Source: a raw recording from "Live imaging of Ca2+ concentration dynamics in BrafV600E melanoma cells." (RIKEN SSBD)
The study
The authors ask what triggers Ca2+ transients in mouse tumour cells, used as a proxy for prostaglandin E2 secretion. They combine intravital imaging, cultured-cell recordings and whole-mouse bioluminescence.

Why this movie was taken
It is one of a set of 3-minute recordings made in sequence in six dishes of parental or Tbxa2r-knockout (no thromboxane A2 receptor) cells, as medium and then thromboxane receptor agonists were added. This one is the baseline of a parental dish (WT2 by file name), before any addition. The BrafV600E mouse melanoma cells are serum-starved and express GCaMP6s. Wide-field, 40x; 19 frames about 10 s apart (4 s exposure), 0 to 180 s; 0.568 µm per pixel. Left: GCaMP6s in grey, brighter when cytosolic Ca2+ rises, fixed contrast, gamma 0.7. Right: dF/F of the same field, black (0) through red and yellow to white (1 or more). F is each pixel's 20th percentile over the movie, background included; field-wide brightness changes were subtracted. Movement and focus shifts also appear in dF/F; a rise lasting the whole movie does not. Images are binned 5 x 5, hot pixels rejected, lightly smoothed. Brief events between frames may be missed.

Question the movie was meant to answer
What Ca2+ activity, if any, do parental cells show before anything is added?

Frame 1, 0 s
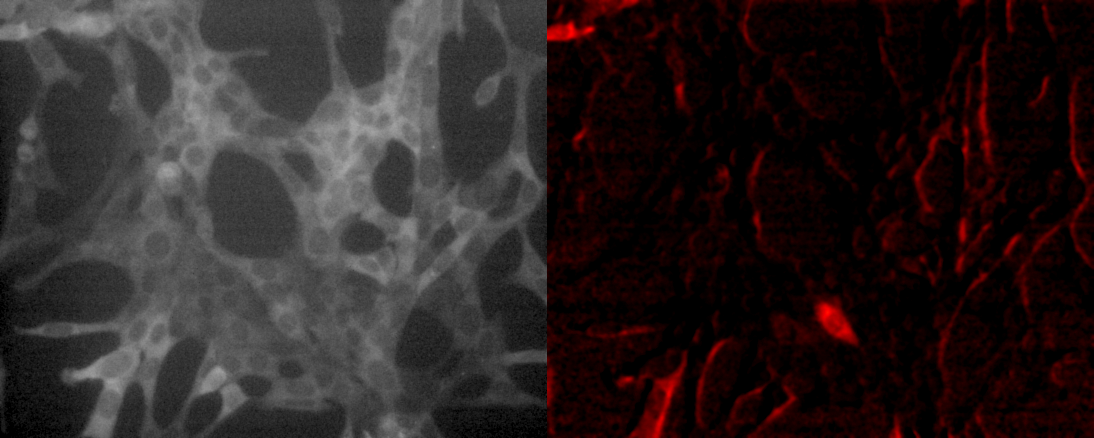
These BrafV600E melanoma cells grow as a branching, partly piled-up network of spindle-shaped and polygonal cells around cell-free gaps. GCaMP6s fills their cytoplasm and is mostly excluded from nuclei, so many cells appear as bright rings around a dimmer nucleus. In cells generally, Gq-coupled receptors, including the thromboxane receptor, activate phospholipase C; IP3 then releases Ca2+ from the ER, and pumps clear it over seconds to minutes. Raised Ca2+ can activate cytosolic phospholipase A2, freeing arachidonic acid for prostaglandin E2 synthesis, which is why Ca2+ transients serve here as a proxy for secretion. This dish still has its receptor but has received no agonist, so the recording asks whether the cells signal on their own.

Most cells are near their own baseline, but one spindle-shaped cell below the large central gap has elevated Ca2+: dF/F is raised throughout its body, less so over the nucleus. A single frame cannot show whether its Ca2+ is rising or falling. A neighbour is faintly raised, and elongated cells at the lower-left and upper-left margins may be active too, though movement could contribute. Thin crescents along gap borders fit cell movement or focus drift better than Ca2+. Static GCaMP6s differences may reflect expression, cell thickness or resting Ca2+.

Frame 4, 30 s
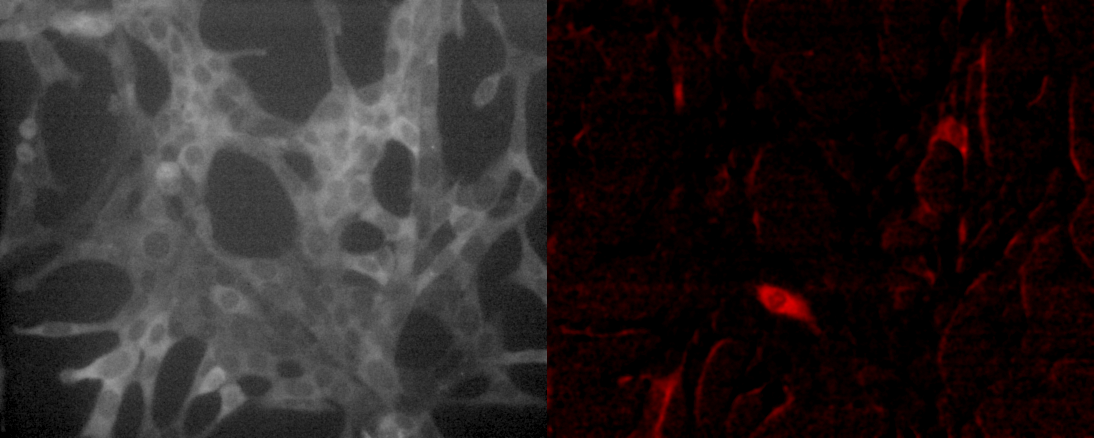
Parental cells are producing brief, cell-by-cell Ca2+ transients without added agonist. The spindle cell that was active at the start stays high at 10 s, then falls to about a fifth of that by 20 s, so most of its Ca2+ is cleared within about 10 s. As it falls, an adjacent cell about 30 µm away begins to rise, and by 30 s its whole cytoplasm is raised around a dimmer nucleus. This looks like store release followed by pump clearance, though Ca2+ entry could contribute.

The order suggests a neighbour-to-neighbour relay, perhaps through released ATP or gap junctions, but one pair sampled every 10 s cannot exclude coincidence; autocrine thromboxane is equally untested.

A long, thin process above the oval gap is already raised along its upper part at 10 s; by 20 s the signal is strongest further down and reaches the gap's edge, so Ca2+ probably travels along it. At 30 s it has faded and a cell body touching its lower end is raised, perhaps the same cell or a neighbour.

Of the two upper-left cells, the one at the margin declines from the start while the next peaks at 10 s, and both are nearly quiet by 30 s, which is too quick for slow drift and fits Ca2+. Thin border outlines persist, still fitting drift. Most cells remain quiet.

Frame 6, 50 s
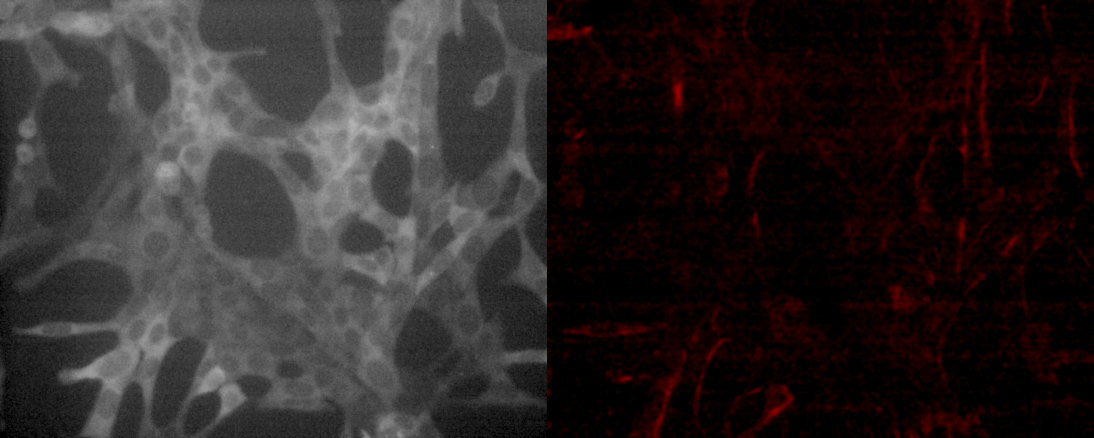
The cells that were signalling clear their Ca2+, and the network returns almost to rest. The cell below the large central gap falls to roughly half its signal by 40 s and is near baseline by 50 s. Its decay lasts 10 to 20 s, consistent with pumps returning Ca2+ to the ER and out of the cell once release stops. The cell body above the oval gap also fades by 40 s and is quiet by 50 s, which supports a real transient there, since its neighbouring outlines persist.

As the central cell declines, cytoplasm just beside it rises weakly at 40 s and has nearly faded by 50 s. It is the cell that was faintly raised at the start, and the first spindle cell stays at baseline, so this is a third cell; it keeps a local relay possible, but the signal dies out rather than spreading. The cell at the upper-left margin rises a second time at 40 s, more weakly than at the start, so one cell can signal repeatedly within a minute. The lower-left cell, raised since the start, drifts down to near baseline by 50 s, probably a slow recovery. A small patch below the smaller right-hand gap is slightly stronger at 50 s, too weak to call a transient yet. Without agonist, activity so far is sparse and self-limiting.

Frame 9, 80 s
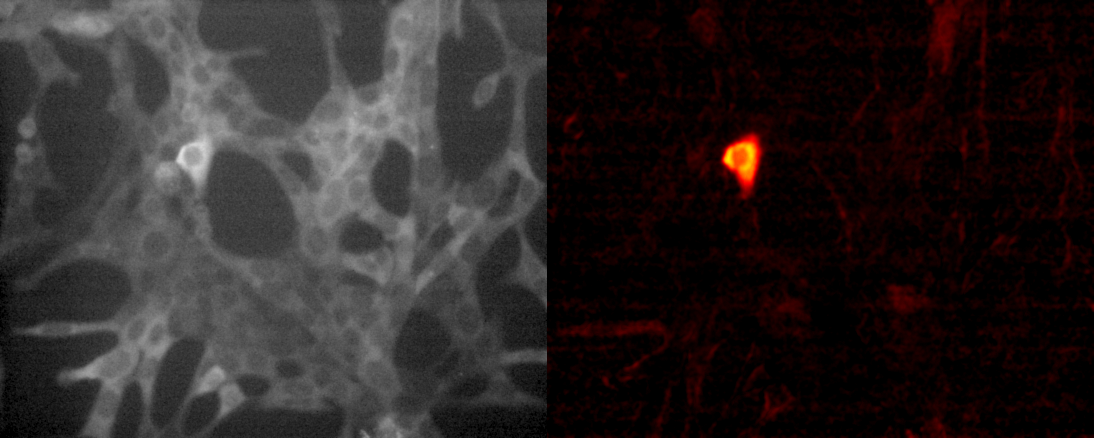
A parental cell at the upper-left edge of the large central gap now starts the strongest Ca2+ transient so far, still without agonist. It is at rest at 60 s, weakly raised throughout its body at 70 s, and much higher at 80 s, when its GCaMP6s fluorescence also clearly brightens. The weak-then-strong rise fits slow early release that becomes regenerative as Ca2+ sensitizes IP3 receptors, though the 70 s exposure may simply have caught the onset. The nuclear region rises less, and wide-field blur from cytoplasm above and below it could account for that signal.

Touching neighbours stay near baseline, and no chain of active cells links this one to the earlier pair, so it probably fired independently. That weakens a relay as the general explanation.

The patch below the smaller right-hand gap strengthens through 60–70 s and eases by 80 s, probably a weak, slow Ca2+ rise. The strand at the upper right brightens diffusely from 70 s; Ca2+ or a focus shift could explain it.

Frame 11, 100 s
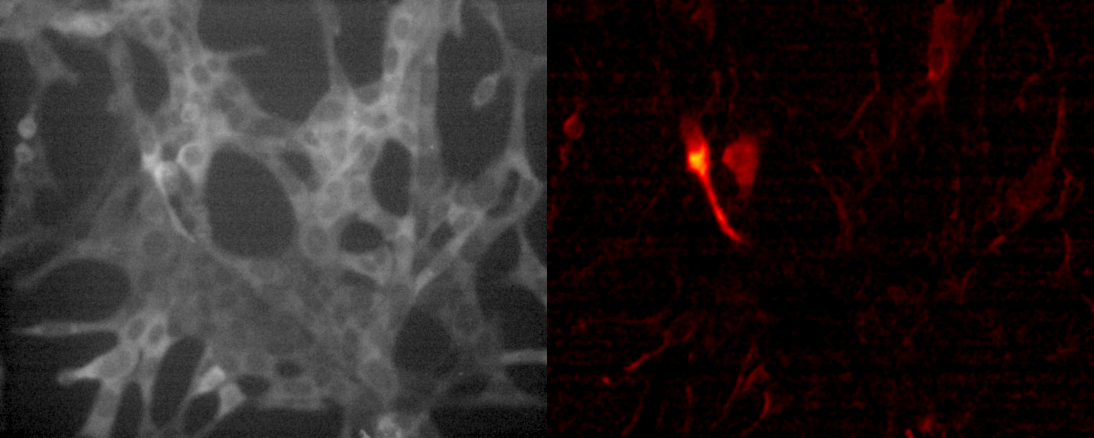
A second cell takes up Ca2+ signalling just as the first lets go. The cell at the edge of the large central gap peaks at 90 s and drops to roughly a third of that by 100 s, so its transient lasts about 30 s and clears quickly. At 90 s a slender cell about 30 µm away begins to respond: its long process is already raised while its body is only weakly so. By 100 s the process has changed little and the body has become the brightest part, so Ca2+ probably spread from process to body, as regenerative store release can. A thin process, with much membrane per volume, may also simply respond sooner.

This second neighbouring pair makes my earlier doubt about a relay too strong: short-range ATP or gap-junction signalling is plausible again, though coincidence remains possible.

The patch below the smaller right-hand gap has fallen to about half its peak, fitting a weak, slow transient. The upper-right strand holds a low plateau instead of climbing further. The one-way slide of the field continues over the same period, so lateral drift alone is a poor explanation; a slow Ca2+ rise is more likely, though focus is not excluded.

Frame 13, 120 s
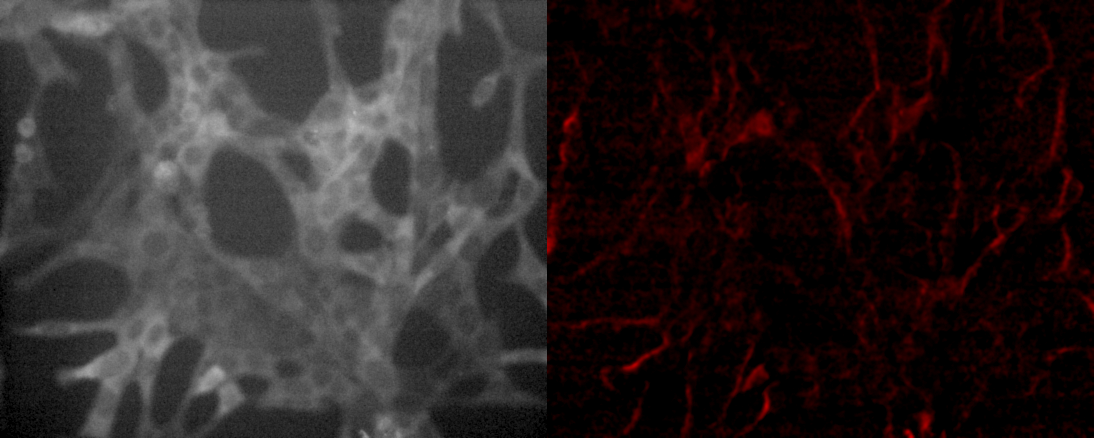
The slender cell ends its transient: its Ca2+ is still high at 110 s but almost back to baseline by 120 s, a duration of about 30 s, like its neighbour's. As its process and the brightest part of its body decline at 110 s, the far end of the body rises above its 100 s level. That progression from process to near body to far end supports an intracellular Ca2+ wave over the idea that the thin process simply responded sooner. The neighbour that fired first is nearly at rest by 110 s.

Cytoplasm at the top edge of the large central gap, close to that first cell, rises weakly at 110 s and more at 120 s. Border outlines strengthen nearby as the field slides, but this is a cell-sized patch, broader than such an outline, so a weak third response is the likelier reading; its low amplitude makes it slim evidence for a relay. A similar but fainter patch appears between the upper gaps.

The upper-right strand loses its broad signal between 100 and 110 s, leaving mainly thin outlines. A drop while the drift continues in one direction makes a slow Ca2+ event more plausible, without excluding focus.

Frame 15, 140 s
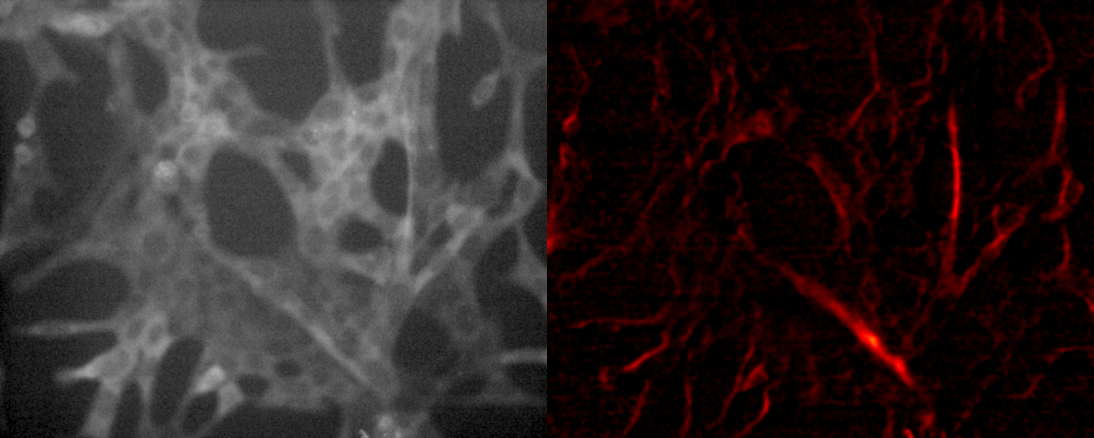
A long spindle cell running diagonally below the central gap now carries a Ca2+ wave along its length. It is at rest at 120 s. By 130 s its end farther from the gap is strongly raised, while the rest shows only a faint rise. By 140 s the signal fills most of the cell and its peak has moved toward the gap as the first hot spot declines. The front covers roughly 50 µm in 10 s, about 5 µm/s, probably regenerative store release passing from one ER region to the next, although two cells aligned end to end could look similar.

A slender process beside the right-hand oval gap fires separately by 140 s. Its GCaMP6s also brightens visibly, and more than other gap borders do, so drift alone is unlikely. Its upper part overlaps the lower part of the thin process that was active at 20 s, so this may be the same cell firing again. No clear chain links it to the diagonal cell, so independent firing is as plausible as a relay.

The possible third responder above the central gap stays weakly raised at 130 s and eases slightly by 140 s, while the patch between the upper gaps fades. A local relay there is neither strengthened nor ruled out.

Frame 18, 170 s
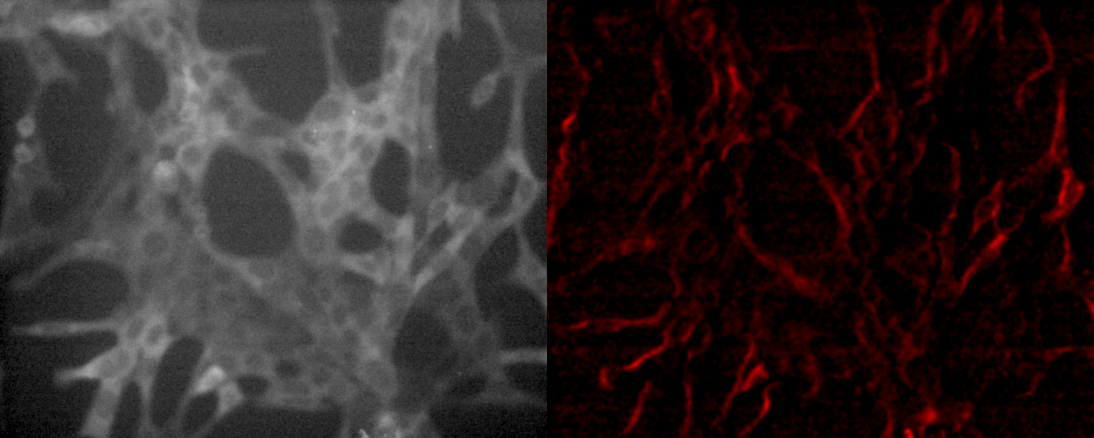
The parental cells clear their latest Ca2+ transients, and the network again approaches rest. The diagonal spindle cell recovers in the order in which it rose: by 150 s the end farther from the central gap has faded most and the weaker remaining signal is centred nearer the gap. By 160 s only the gap-side part is clearly raised, and a weak remnant lingers there at 170 s. This sequential clearance supports a travelling release wave followed by pump uptake, though two aligned cells remain possible. The slender process beside the oval gap falls to a thin outline by 150 s, a briefer event with no sign of passing to its neighbours.

In the upper-left strand, a small patch of cytoplasm begins to rise at 150 s, peaks at 160 s with its GCaMP6s brightening too, and weakens by 170 s, probably another brief, isolated transient. A cell at the right margin jumps at 150 s, peaks at 160 s and is falling by 170 s. Its whole body brightens, not just a border, and the signal reverses while the field keeps sliding slowly one way, so this is probably a Ca2+ transient and not drift. Unstimulated activity therefore remains sparse, asynchronous and self-limiting.

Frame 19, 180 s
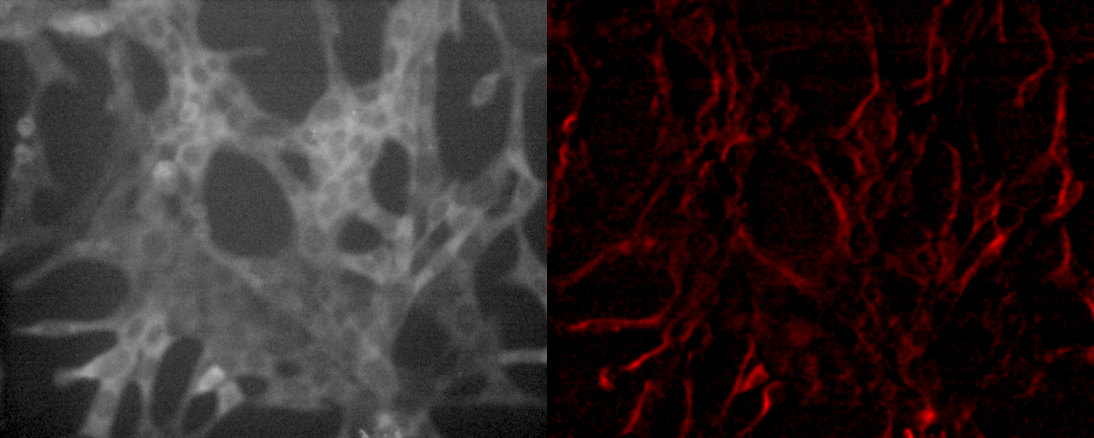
The parental cells end the baseline close to rest, with no strong new Ca2+ transient. The diagonal spindle cell finishes clearing: the broad signal at its gap-side end shrinks toward a thin border outline, and the upper-left patch fades too, confirming that event was brief. The right-margin cell has fallen to about half its peak, completing most of a transient with a slower tail than the others. A faint rounded patch in the dense cell sheet below the central gap is too weak to call a transient. Persistent outlines along gap borders fit slow lateral drift: the whole field has slid by about 2 µm in one direction since the start.

Without agonist, then, these serum-starved cells do signal: about ten clear transients in three minutes, mostly lasting 10–40 s, some probably travelling within a cell, none spreading through the network. Store release followed by pump clearance is the likely mechanism. The trigger is unidentified; autocrine thromboxane needs the knockout dishes as a test. Prostaglandin release was not measured here, and in MDCK epithelial cells only about one Ca2+ transient in ten was followed by detectable prostaglandin E2 signalling to neighbours (PMC10945702).

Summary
These serum-starved BrafV600E melanoma cells form a partly piled-up network that is mostly quiet but contains occasional spontaneous Ca2+ transients. In cells generally, IP3-driven ER release raises cytosolic Ca2+ and pumps clear it; that mechanism probably operates here but was not tested.

A spindle cell below the central gap was active from 0 to 10 s, and a neighbour followed at 20–40 s. Two adjoining upper-left cells were active at 0–20 s, and the one at the margin rose again at 40 s. A thin process above the oval gap was raised at 10–20 s and a cell body at its lower end at 30 s; the network was nearly at rest by 50 s. A cell at the central gap's upper-left edge fired at 70–100 s. Its slender neighbour followed at 90–110 s, with Ca2+ apparently moving from process to body. A diagonal spindle cell then carried a probable wave from 130 to about 160 s, while a process beside the oval gap fired around 140 s. A brief upper-left strand event and a right-margin cell both peaked at 160 s. Weaker, slower rises appeared below the smaller right-hand gap (peak 70 s), in the upper-right strand (70–100 s) and above the central gap (110–140 s). By 180 s mainly border outlines remained; these had shifted from the left to the right side of the central gap because the whole field slid slowly by about 2 µm.

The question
Yes: before anything is added, parental cells show sparse, asynchronous transients. About ten are convincing, mostly lasting 10–40 s, and none spread through the network. The movie answers this clearly for this dish, best at 0–30 s, 80–110 s and 130–150 s; 50 s shows near-rest between events. The exact rate is only partly answered, because brief events may be missed, wide-field overlap dilutes weak ones, and drift adds outlines along gap borders. A Ca2+ rise lasting all 180 s would not appear in dF/F. Baseline recordings of two sister parental dishes also show a few transients, so this is not peculiar to one dish, but three dishes cannot fix a typical rate. None shows whether thromboxane receptors contribute, or whether prostaglandin E2 is secreted; in MDCK cells only about one transient in ten evoked detectable prostaglandin E2 signalling (PMC10945702).

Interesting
1. Ca2+ probably travels within elongated cells, most clearly along the diagonal cell at 130–160 s, where rise and recovery follow the same order and the front covers roughly 50 µm in 10 s. This could mean regenerative release from a local initiation site. I am moderately confident; two aligned cells could look similar. Faster confocal imaging with a membrane marker, then ER-store depletion or IP3-receptor inhibition, would test it.

2. Two neighbouring pairs, each about 30 µm apart, fired in succession (0–40 s and 70–110 s). Short-range ATP or gap-junction signalling could link them, but confidence is low because other events were isolated. Compare neighbour timing with shuffled controls across dishes, then add apyrase or gap-junction blockers.

3. Many of the strongest transients were in slender or gap-edge cells, while the packed sheet stayed mostly quiet apart from the first pair of spindle cells, which fired inside it. Shape or contact state might set excitability, but background from overlapping cells could hide sheet transients, so confidence is low. Confocal imaging of sparse and dense cultures, or mosaic GCaMP6s expression, would separate these.

